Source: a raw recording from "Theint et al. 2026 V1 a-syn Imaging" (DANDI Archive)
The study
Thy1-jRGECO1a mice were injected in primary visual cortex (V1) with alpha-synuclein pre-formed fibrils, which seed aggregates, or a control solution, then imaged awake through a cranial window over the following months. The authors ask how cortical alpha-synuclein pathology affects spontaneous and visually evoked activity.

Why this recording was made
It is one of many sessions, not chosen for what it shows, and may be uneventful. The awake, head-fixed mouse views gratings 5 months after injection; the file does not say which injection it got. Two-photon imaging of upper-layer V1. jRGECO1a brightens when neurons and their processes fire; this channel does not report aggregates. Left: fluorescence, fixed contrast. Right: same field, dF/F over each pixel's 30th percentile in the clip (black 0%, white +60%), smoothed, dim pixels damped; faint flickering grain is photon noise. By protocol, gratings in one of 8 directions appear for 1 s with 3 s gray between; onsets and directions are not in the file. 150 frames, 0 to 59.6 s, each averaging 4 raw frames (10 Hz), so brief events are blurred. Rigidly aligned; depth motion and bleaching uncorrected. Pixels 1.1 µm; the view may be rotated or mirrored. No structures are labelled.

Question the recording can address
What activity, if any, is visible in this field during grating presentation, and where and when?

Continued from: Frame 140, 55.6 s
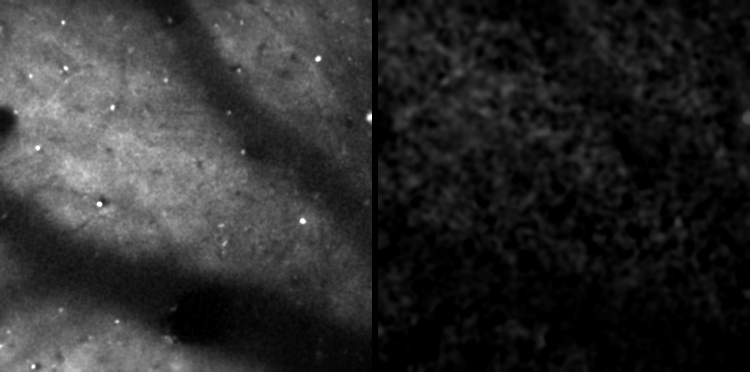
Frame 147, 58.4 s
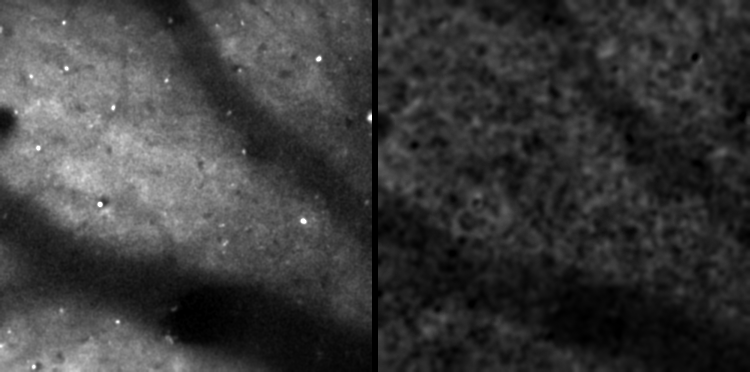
The neuropil stays at or just below baseline from 56.0 to 58.0 s, then brightens across the field to 11% within one 0.4 s step at 58.4 s. This continues the spacing of the rises since 42.8 s, near the 4 s grating cycle, so shared visual input is a good candidate. The bright puncta do not brighten with it. They do blur slightly at 58.4 s, which suggests small movements of the brain as the neuropil switches on, so arousal may contribute.

At 56.0 s a compact body with thin processes running from it stands out in the broad tissue between the vessels, at about 23% while its surroundings are near 4%. It lies beside a sharp punctum, not on it, and its form, about 15 µm across with the blur, suggests a small cell body or dendritic branch point. The same site was raised at 49.2 to 49.6 s. It is almost gone by 56.4 s, which is within the decay reported for Thy1-jRGECO1a mice [PMC6181368], so brief firing is plausible, although a brief focus change cannot be excluded.

At 58.4 s ring-like signals around and below a punctum in the central neuropil could be a cell rim, but the slight movement would also produce them. No single grating can be assigned.

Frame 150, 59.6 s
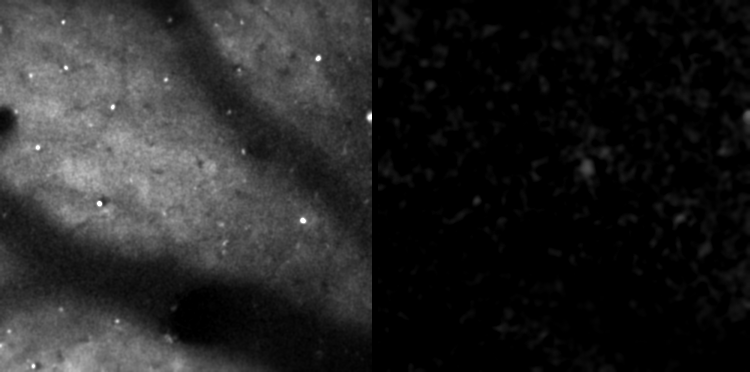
The neuropil peaks at 58.8 s at about 17%, its strongest shared rise, weakens to 12% at 59.2 s, then drops just below baseline by 59.6 s. Shared input followed by calcium clearance could explain this course. Two puncta, which should not fire, brighten a little in dF/F at 59.6 s, so slight movement is present, but too little to account for the whole drop. The ring-like signals of 58.4 s are gone by 58.8 s, which weakens the cell-rim reading.

A compact structure in the central neuropil beside the upper vessel stands at about 30% at 58.8 and 59.2 s, and about 18% at 59.6 s against surroundings near rest. It sits on the brightest side of the ring seen at 47.2 s, and outlasting the neuropil suits a calcium transient in a small cell or neurite. The spot beyond the upper vessel fires again, from 36% at 58.4 s to 56% at 58.8 s and 32% at 59.2 s, and is still at 19% at 59.6 s. A curved streak near the dark hole at the tissue edge is up from 58.4 to 59.2 s and fades with the neuropil.

The clip ends with sparse local firing on top of a strong shared rise, but the rise cannot be tied to a known grating.

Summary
Upper-layer V1 shows shared swings in neuropil activity, together with a few small structures that fire repeatedly. Dendrites and axons expressing jRGECO1a fill the tissue between and beyond two probable surface vessels. When they fire, calcium enters and brightens the indicator; pumps and exchangers then clear it.

The neuropil ranges from about 8% below to 17% above baseline. It peaks at 2.0, 10.0, 20.4, 24.8, 36.8, 39.2, 47.2, 54.8 and 58.8 s, with weaker rises between. Lulls come near 8, 16, 19.6, 23.6, 28, 32, 36, 44, 48.4, 51.6 and 56 s. Bright puncta, which should not fire, change by only about 3% and slightly the opposite way, and dark spots keep their contrast. Depth motion or laser power therefore explains little of the swing. Falls within 0.4 s suit the 110 to 180 ms half-decay measured in V1 cells of Thy1-jRGECO1a mice [PMC6181368].

A compact structure near the lower vessel fires about eight times up to 22 s, weakly at 28.8 and 30.0 s, and hardly afterwards. A short process in the central neuropil fires at 0.8–2.0, 4.8, 9.6, 17.2, 24.8–25.6 and 36.8 s. A spot beyond the upper vessel fires strongly at 38.8–39.2, 54.4–55.2 and 58.4–59.2 s. Briefer events include a spot at 40.4–41.2 s and a body with processes at 56.0 s.

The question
The movie answers much of this. Shared activity is present on both sides of the vessels, and sparse local activity is best supported at three recurring sites: near the lower vessel, in the central neuropil and beyond the upper vessel.

The shared activity follows the 4 s protocol period better than neighbouring periods. Across 15 cycles, lulls cluster at one phase and the average cycle rises and falls by about 6%; the rhythm is clearest after 28 s. Four other grating recordings, one from this mouse, also favour 4 s, while the black-screen recording from this mouse shows no rhythm distinguishable from chance fluctuations. Visual drive is therefore likely for part of the neuropil signal, directly or through arousal at each stimulus. It accounts for only about a fifth of the variance; arousal and movement may supply much of the rest. Onsets and directions are missing, so no rise can be matched to a particular grating, and tuning cannot be read. Nothing here bears on alpha-synuclein, since the injection is unknown and aggregates are not reported.

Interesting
1. The spot beyond the upper vessel has its largest transients at the same part of the 4 s cycle (about 38.8, 54.8 and 58.8 s) and skips most cycles. A direction-tuned cell or dendrite answering its preferred grating would do this; so would one recruited only in aroused cycles. Moderately likely to be visual. Stimulus order and pupil or running traces would decide.

2. The compact structure near the lower vessel is very active early and then falls almost silent, while bright puncta keep their brightness. A change in its input or in the animal's state is likelier than a lasting loss of focus, but only a z-stack and behavioural video could show this.

3. A ring with a dark centre appears near the upper vessel at 47.2 s, and a compact signal on its brightest side returns at 58.8–59.6 s. This could be a layer 1 cell with an indicator-free nucleus, or neuropil around a capillary. Confidence is low. A z-stack with a vessel dye would separate these.

4. Slight sideways shifts or blur of the puncta accompany some strong rises (36.8 and 58.4 s). Movement with arousal could link the two; confidence is low. Running and pupil records would test it.

